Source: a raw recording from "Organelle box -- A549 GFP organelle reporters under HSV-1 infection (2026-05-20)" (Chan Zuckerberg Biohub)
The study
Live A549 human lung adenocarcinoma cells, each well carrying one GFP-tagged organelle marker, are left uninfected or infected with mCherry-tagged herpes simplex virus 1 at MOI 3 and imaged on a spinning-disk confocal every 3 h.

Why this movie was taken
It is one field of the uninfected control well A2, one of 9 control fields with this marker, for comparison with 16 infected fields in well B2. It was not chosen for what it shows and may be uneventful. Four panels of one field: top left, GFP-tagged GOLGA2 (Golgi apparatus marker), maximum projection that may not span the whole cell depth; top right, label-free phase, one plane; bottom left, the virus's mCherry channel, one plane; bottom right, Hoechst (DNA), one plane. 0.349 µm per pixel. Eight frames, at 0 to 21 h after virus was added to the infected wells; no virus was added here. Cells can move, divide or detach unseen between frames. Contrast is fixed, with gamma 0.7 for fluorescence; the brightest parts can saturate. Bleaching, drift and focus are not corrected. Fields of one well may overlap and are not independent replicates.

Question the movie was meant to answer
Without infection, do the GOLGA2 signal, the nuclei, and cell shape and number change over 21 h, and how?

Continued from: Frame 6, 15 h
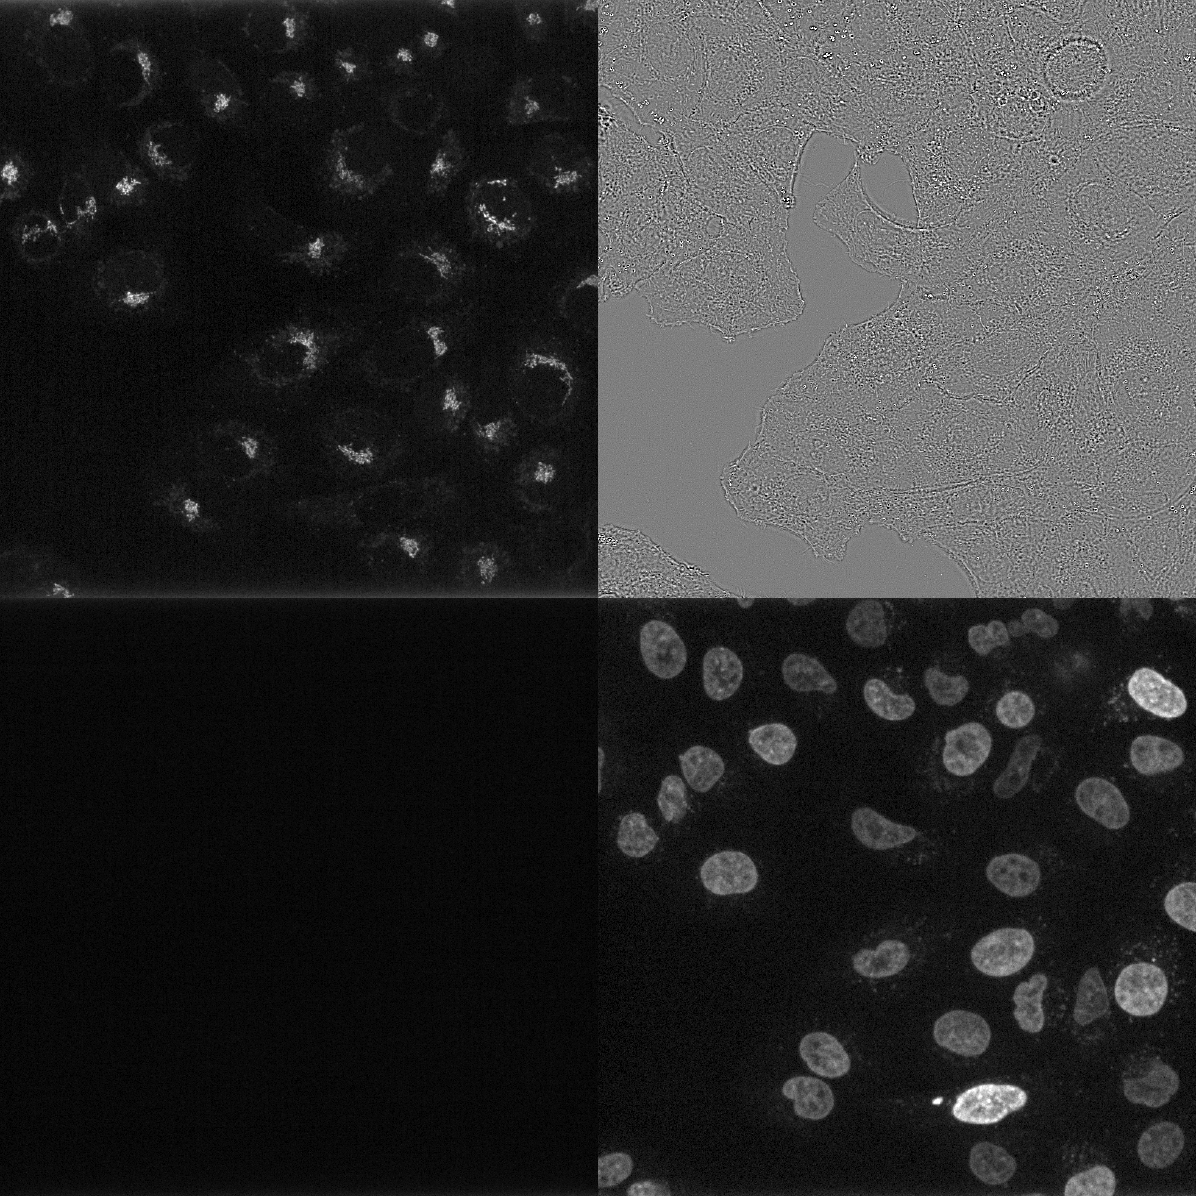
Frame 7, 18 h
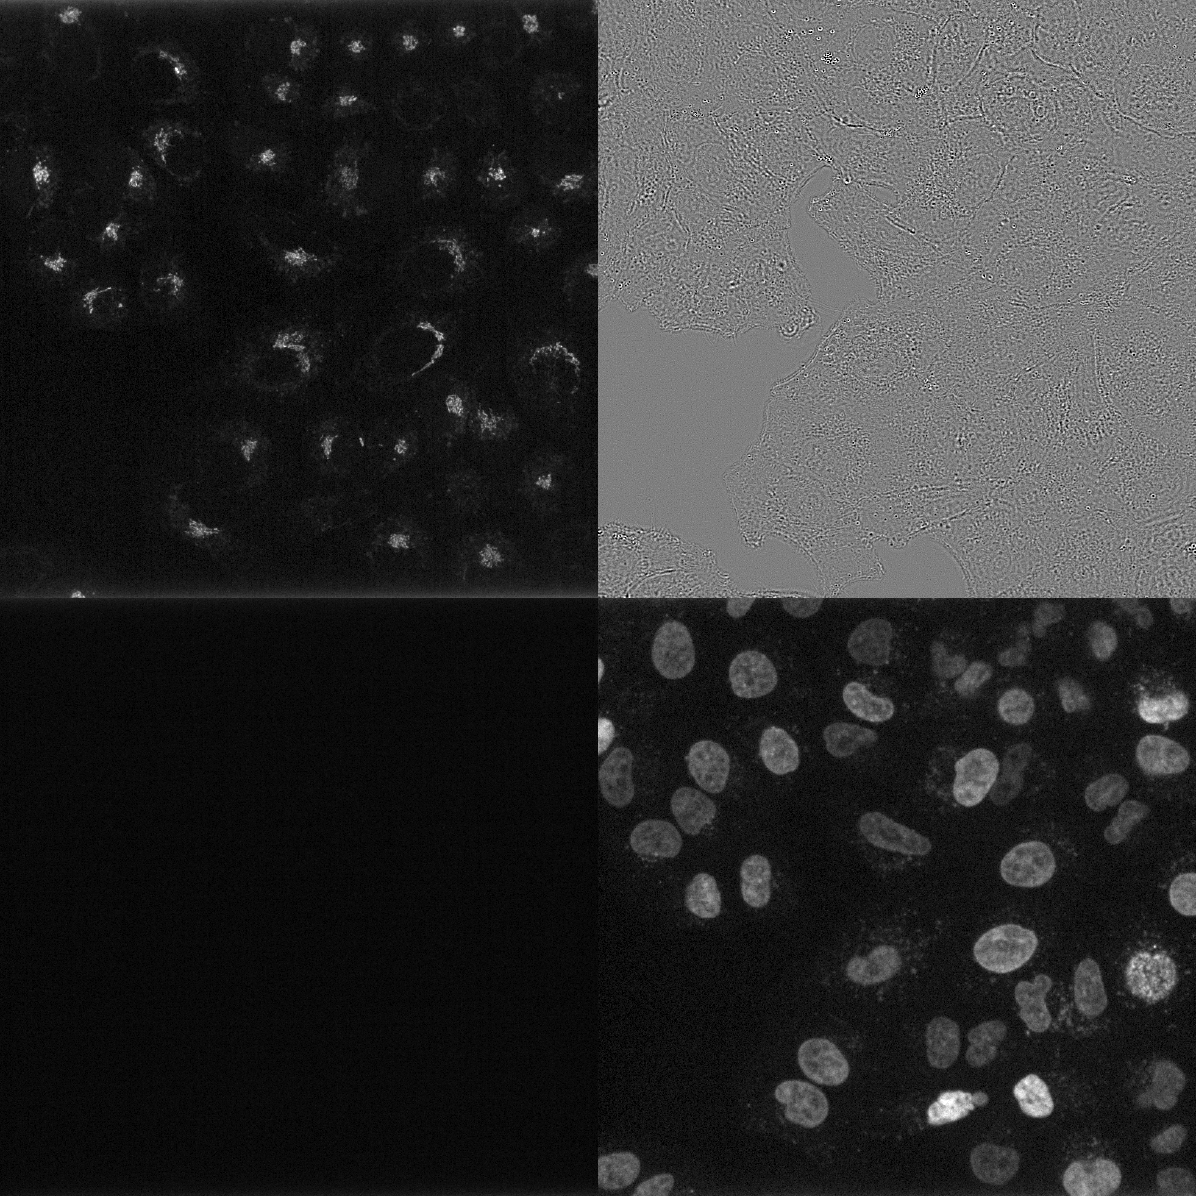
The uninfected cells are dividing in a burst. Where the cell with Golgi fragments around its nucleus lay at 15 h, two smaller nuclei now sit, each beside its own small GOLGA2 cluster about 20 µm apart, which supports G2 ribbon unlinking. Three other cells, at the left island margin, in the lower centre and in the upper island, have also very probably become pairs. Between the Golgi of the lower-centre pair lies a short GOLGA2-positive rod, perhaps at a midbody. The rounded cell near the top right has been replaced by flat cells with two new nuclei, favouring mitosis over detachment.

The saturated nucleus is now two bright nuclei holding nearly equal Hoechst signal, one with a dimmer bleb, so that cell very probably divided despite its abnormal staining.

The loose ribbons of the left pair seen at 15 h have compacted, supporting gathering after mitosis. At right, a large nucleus has coarse, speckled chromatin, probably prophase. Its Golgi remains a perinuclear arc but has lost over a third of its clustered signal since 15 h, so chromosomes are condensing before full Golgi dispersal. Near the right border, a bright nucleus has become irregular and its Golgi has shrunk to a few spots, so that cell may be entering mitosis too.

Spreading cells have closed the enclosed oval hole and narrowed the channel between islands.

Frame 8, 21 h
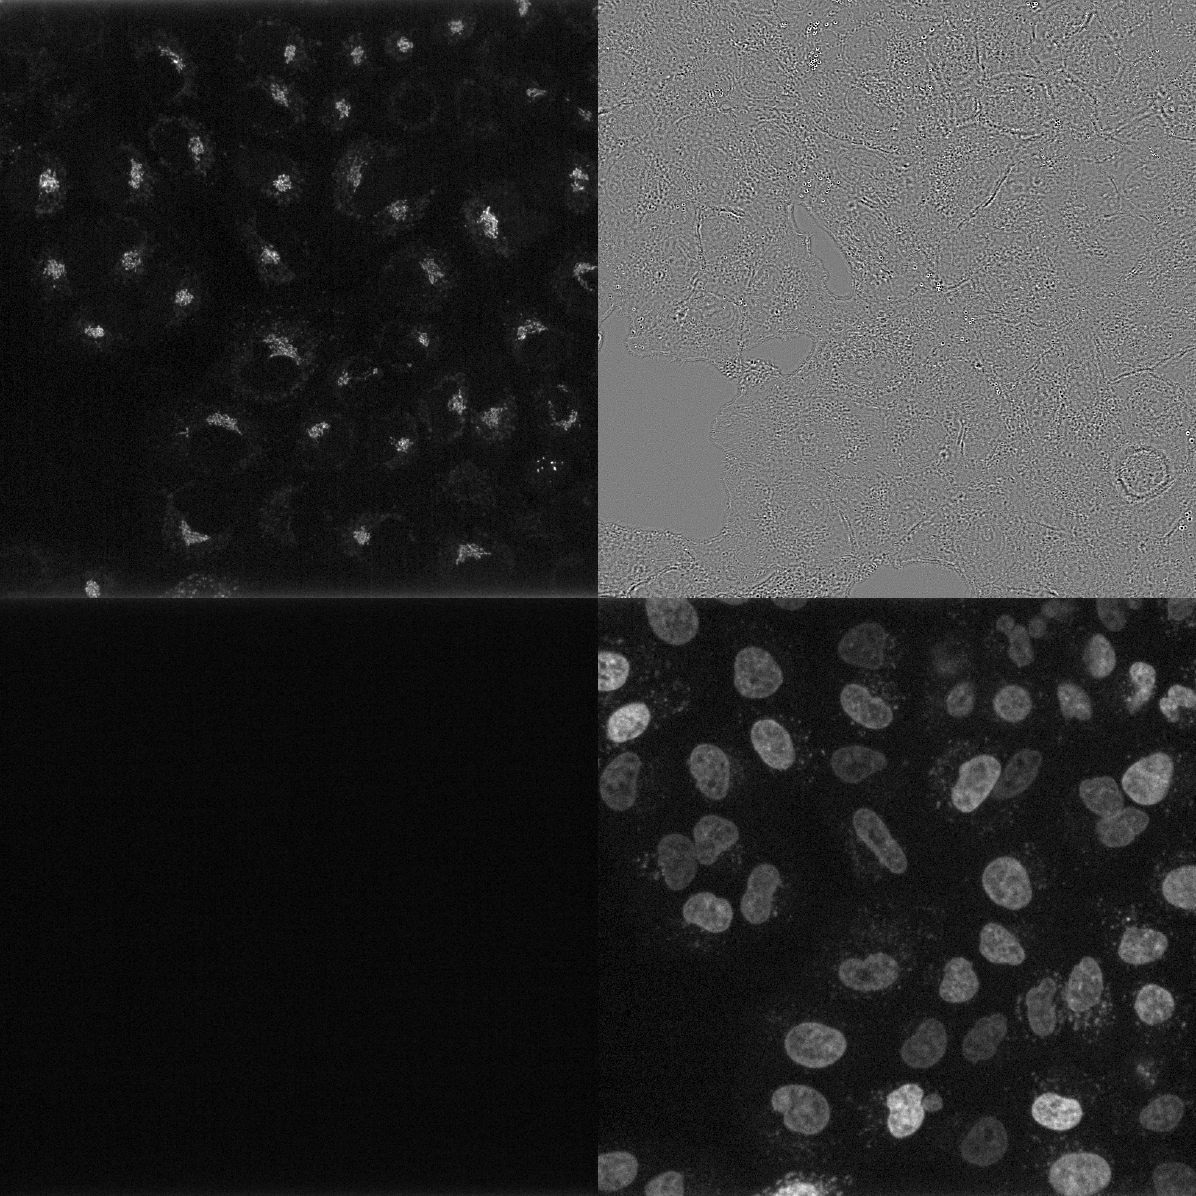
The uninfected cells are still dividing. The right-hand cell read as prophase at 18 h is now very probably two cells with equal Hoechst signal, confirming that call: one has a compact GOLGA2 cluster, the other a looser arc still gathering. The large cell beside it, whose Golgi was a long arc along its nucleus, is also very probably a pair, as is the right-border cell whose Golgi had shrunk. The earlier midbody-like rod is gone, as expected if those sisters have separated.

The pair from the cell whose Golgi fragmented at 15 h behaves differently. Its two nuclei now touch, and the separate Golgi of 18 h are replaced by one large GOLGA2 cluster beside both. Cytokinesis may have failed, leaving a binucleate cell, or two sister Golgi may simply abut; no clear border settles it.

The two Hoechst-bright nuclei have moved from about 28 to 53 µm apart, supporting division of the abnormal cell; one kept its bleb.

At lower right, a cell has rounded up, its GOLGA2 reduced to a few bright spots and its DNA faint and ragged. Mitosis above the imaged plane is likely, but death cannot be excluded.

Spreading cells have bridged the channel, leaving small pockets and one larger bare area at the left, together about 7% of the field against 39% at 0 h. Over 21 h, these uninfected cells crowded by division and spreading, Golgi dispersal was mostly transient, and the virus channel stayed empty.

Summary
In these uninfected A549 cells, interphase Golgi membranes usually gather beside the nucleus, probably through dynein transport toward the centrosome. GOLGA2 helps hold the ribbon together; it disperses at mitosis and regathers in the daughters. At 0 h the cells formed islands, most with a compact GOLGA2 cluster or arc. One cell had probably divided by 3 h. At 6 h a metaphase cell rounded up with its Golgi reduced to haze, and by 9 h two respread daughters carried compact clusters. A probable anaphase at the left edge followed at 9 h and had very probably completed by 12 h. At 15 h one interphase cell surrounded its nucleus with Golgi fragments; by 18 h it had two nuclei with separate Golgi, amid a burst of divisions that continued at 21 h. By then those two nuclei touched and shared one Golgi site, so that division may have ended in a binucleate cell. Meanwhile cells migrated and spread, joining islands from about 9 h and cutting bare substrate from about 39% to 7% of the field. The virus channel stayed empty.

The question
Mostly answered for this field. Cell number rises: about 30 nuclei at 0 h become about 55 at 21 h, mainly through division, although cells crossing the borders also contribute; three other control fields rise similarly. Separate islands become a nearly continuous sheet with one larger gap at the left. Nuclei keep their shapes, including persistent lobing, apart from cell-cycle changes, but their mean Hoechst brightness falls by about 37% (31 to 50% in the other three). Cells that did not visibly divide dim too, so dye dilution at replication and division may combine with bleaching, dye loss and focus. GOLGA2 mostly stays compact; dispersal is confined to a few interphase cells and to mitosis, and usually reverses (6–9 and 15–18 h). Total GOLGA2 signal changes little (down 9% here, within 3% in the other three) while nuclei multiply, so each cell holds less, and clusters are 9 to 27% dimmer by 21 h. In one infected field, by contrast, clustered GOLGA2 signal falls by about 70%, breaks into many small pieces, and cells fail to multiply. One rounded cell at 21 h remains unresolved. Sampling every 3 h could miss brief events, and fields of one well are not independent replicates.

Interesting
1. Cells accumulate small Hoechst-positive spots around many nuclei. Detected spots rise four- to sixfold from 0 to 21 h in all four control fields, faster than nuclei, but not in one infected field. They coincide with weak puncta in the GOLGA2 channel, while bright nuclei do not show there, so simple Hoechst bleed-through is unlikely. Autofluorescent lysosomes that also trap dye are my best guess; mitochondrial DNA, debris or mycoplasma remain possible. LysoTracker, a mitochondrial marker, dye-free wells, unlabelled cells and mycoplasma PCR would separate these.

2. A Hoechst-saturated cell with a probable micronucleus migrated 12 to 17 µm per 3 h and very probably divided by 18 h into two nuclei of nearly equal Hoechst signal. It may carry extra DNA, or export Hoechst poorly through ABCG2, a known Hoechst exporter [PMC5381900]. I am confident of the division, not of the cause. Faster imaging, FISH or DNA content measured after fixation, and an ABCG2 inhibitor would test this.

3. Golgi loosening before mitosis looks different from cell to cell. One cell fragmented its Golgi around an intact nucleus at 15 h; another, at 18 h, kept a thinning arc while its chromatin looked prophase-like. Both produced two nuclei by the next frame, but the first pair may have stayed in one cell. Blocking Golgi unlinking causes binucleation in other cells [PMC10941482], yet this cell's Golgi had visibly come apart, so that would not explain it. Two cells sampled every 3 h give low confidence. Imaging every few minutes with a FUCCI or PCNA reporter, a histone marker and a membrane marker would show the order and whether cytokinesis failed.

